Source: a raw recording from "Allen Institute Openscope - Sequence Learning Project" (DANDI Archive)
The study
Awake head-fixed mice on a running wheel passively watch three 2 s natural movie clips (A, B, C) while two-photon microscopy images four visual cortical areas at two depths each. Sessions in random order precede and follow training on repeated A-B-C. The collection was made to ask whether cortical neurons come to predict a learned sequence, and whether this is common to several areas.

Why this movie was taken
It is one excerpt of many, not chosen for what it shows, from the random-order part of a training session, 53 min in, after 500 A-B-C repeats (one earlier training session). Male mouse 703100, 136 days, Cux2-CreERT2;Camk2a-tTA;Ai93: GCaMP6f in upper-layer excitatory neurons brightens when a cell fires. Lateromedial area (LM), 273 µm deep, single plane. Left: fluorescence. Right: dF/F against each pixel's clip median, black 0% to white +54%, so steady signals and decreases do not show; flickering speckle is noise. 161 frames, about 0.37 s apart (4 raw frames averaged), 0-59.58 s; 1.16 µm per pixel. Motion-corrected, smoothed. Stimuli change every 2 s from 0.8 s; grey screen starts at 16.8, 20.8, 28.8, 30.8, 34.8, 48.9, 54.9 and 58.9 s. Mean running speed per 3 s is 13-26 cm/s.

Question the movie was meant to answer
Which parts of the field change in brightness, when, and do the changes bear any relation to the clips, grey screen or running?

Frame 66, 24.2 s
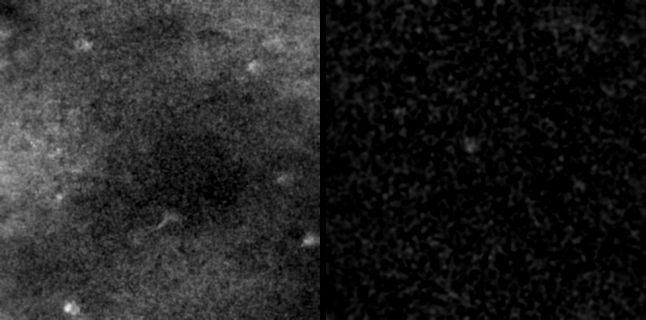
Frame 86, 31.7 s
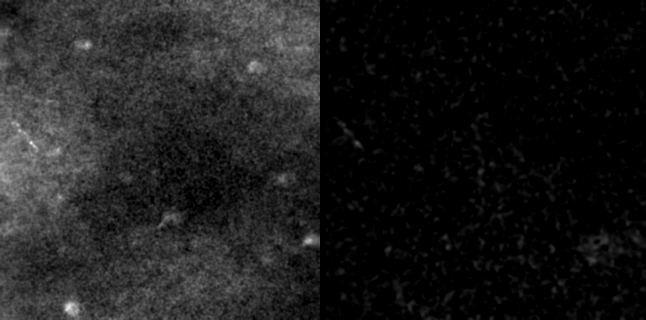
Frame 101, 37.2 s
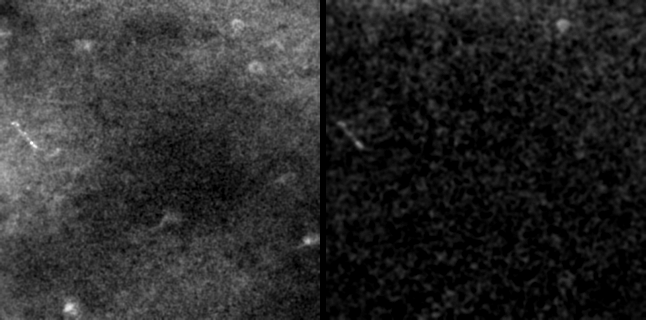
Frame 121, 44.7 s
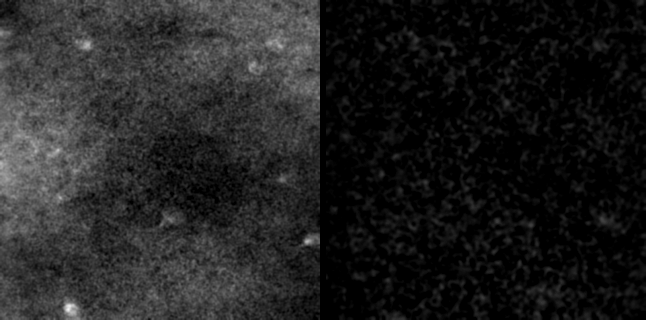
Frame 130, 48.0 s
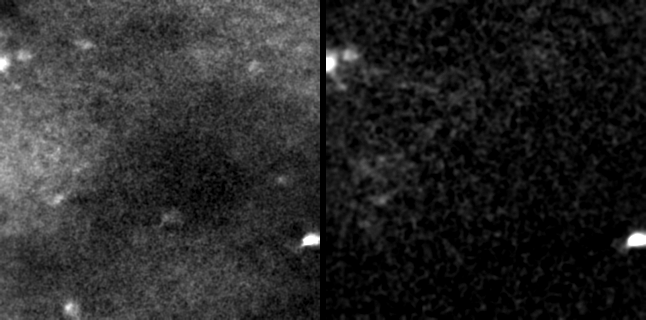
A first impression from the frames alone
A neurite that switches on late in grey, is never seen to start in a clip, and skips the second of two consecutive greys. Seen: the neurite begins in six of seven complete grey periods (from 17.9, 22.3, 30.5, 36.5, 50.3 and 55.1 s), usually 1.1-1.7 s after the clip ends. It fades once clips return and stays dark in the second half of the double grey. It does so after clips B and C alike. Inference: this is too late for a simple offset response plus GCaMP6f rise time. The late start, close to the next scheduled 2 s change, would fit timing since the last clip, a slow release from visual suppression, or an omission-type signal. The missing event argues against firing to grey as such. One start only 0.2 s into grey argues against strict interval timing. Whether it is an axon or a dendrite is unknown.

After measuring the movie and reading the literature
A nerve fibre fires late in blank screens
In one minute of film from one mouse, one thin beaded nerve fibre lit up about one and a half seconds after a film clip gave way to a blank grey screen on all six complete occasions, with one extra early flash, and in the single longer grey it faded by itself.

Three tests the claim needs cannot be run here: alignment to pupil and fast running, greys of varied length, and tracing to a soma. A test that came out against it: once the one early event is counted, the seven start times in grey are no tighter than chance (p=0.29). What follows concerns one process, in one mouse, for one minute.

At the left edge of this LM field a string of beads about 45 µm long is nearly invisible for the first 17 s, when no grey is shown. It then lights late in 6 of 6 complete grey runs. All beads rise and fall together (r 0.90-0.94), as expected of one process of one neuron; the beads suggest an axon, but no soma is in view. Half-rise comes 1.12-1.65 s after grey begins (mean 1.44 s), and the unsaturated dF/F panel agrees (1.52 s). The tissue around does the opposite and faster: it dims as soon as the film disappears. Shuffling the stimulus order 400 times and taking the best pixel anywhere never exceeded 0.51, against 0.76 observed, though I chose the late window after seeing the data.

Several details of the first reading change. The early start at 55.1 s is an extra event, followed by a late one in the same grey. Fading is not caused by returning clips: in the single 4 s grey it decays equally fast. A small event at 2.98 s starts around a clip change, so the process is not wholly silent in clips. No grey follows clip A.

My best reading is a delayed, brief burst after film gives way to grey, by slow release from suppression or rebound; cause and mechanism are untested. A grey-preferring cell with irregular starts and a behavioural response to grey remain serious rivals. An omission signal is weakly supported: order is random, grey is frequent, and nothing precedes ordinary clip changes. Time since the clip and time to the next change cannot be separated.

None of five other movies shows an equal case, and the same plane was not found again. Averaging and smoothing could blur the delay by a frame but not create it.

The nearest known result is preferred times near 300 and 750 ms in V1 grey gaps (PMC10849505); relaxation ramps in passive mice (PMC13496207) and ramps through omissions (PMC12094227) are close. What is left as new is the longer delay and brief form in one LM process. The full session, aligned to pupil and split by number of successive greys, would decide.

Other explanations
1) Behavioural response to grey (pupil, saccade, running): about 15%. For: delays of 1-2 s suit arousal; would allow the early event and irregularity. Against: 3 s mean running is steady in most of the clip; no other detected structure follows the pattern. Needed test, alignment to pupil and running, cannot be run here.
2) Anticipation of the next 2 s change, or omission signal: about 10%. For: half-rise leads the change by about 0.56 s; 500 A-B-C repeats before. Against: order is random and grey fills 7 of 29 complete slots; nothing comparable precedes clip-to-clip changes; no event before the end of the double grey (n=1). Needed test, variable grey length, cannot be run: five of six runs last 2 s.
3) Grey-preferring or suppressed-by-contrast cell with irregular start time: about 15%. For: all 7 strong events start in grey; seven starts not tighter than uniform. Against: silent in the first second in 5 of 6 runs; fades during the double grey.
4) Fast offset response slowed by GCaMP6f: about 3%. Against: the event at 55.1 s shows that the signal can rise within 0.2-0.6 s of grey onset.
5) Chance, or motion, focus or neuropil artefact: about 2%.

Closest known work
NEAREST: PMC10849505 (opened): V1 layer 2/3 cells have preferred times in the grey gap, clusters near 300 and 750 ms, present before training. Same: delayed activity at a set time in grey, not evidently learned. Differs: sub-second delays, 800 ms grey, V1 somata, gratings.
PMC13496207 (opened passages): passive mice, PM and parietal cortex; 17-43% of excitatory visual cells are stimulus-inhibited 'ramp-up' cells, explained by relaxation and not by prediction. Same: passive viewing, grey intervals, rise set by time since stimulus. Differs: population average rises to about 4 s and plateaus; here a brief burst that self-terminated in the one long grey.
PMC12094227 (opened): visual-cortex units suppressed by images ramp through gaps and omissions; OFF responses and temporal expectation suggested. Differs: spiking units, task, ramps.
PMC7043888 (opened): VIP cells ramp in omissions; excitatory cells sometimes respond after stimulus offset. Differs: mainly VIP, task, short gaps.
LEFT AS NEW: only the longer delay (about 1.4 s), the brief burst, and its appearance in one LM process after film clips.

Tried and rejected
Neuropil contamination: rejected, opposite sign. Lateral motion: rejected, mean shift in late grey under 0.02 px. Axial displacement: unlikely but not directly measured; two somata and one dendrite change by under 2%, while a nearby fragment dims 8% with the dimming field. Display clipping: present; timing repeated on unsaturated pixels and in the dF/F panel. Averaging of 4 raw frames, smoothing and motion correction blur timing by up to 0.37 s but cannot create grey-locked events in one process; the one-minute excerpt limits the count to six runs and was not chosen for this structure. Circular time shift: a shift of one frame scores nearly as high, windows being broad, so slot shuffling was used. A hypergeometric count (p about 1e-5) ignores selection and was not relied on. Other structures: a lower-right dendrite-like group is active in the double grey, at 50 s and at 59.6 s, not in the other greys, and a spot at (139,113) early in the first two greys only; neither follows this pattern. Late-grey search with the neurite masked: p=0.11. Template search in rec_16015676: best matches (r up to 0.56) lie elsewhere. A last search was refused.

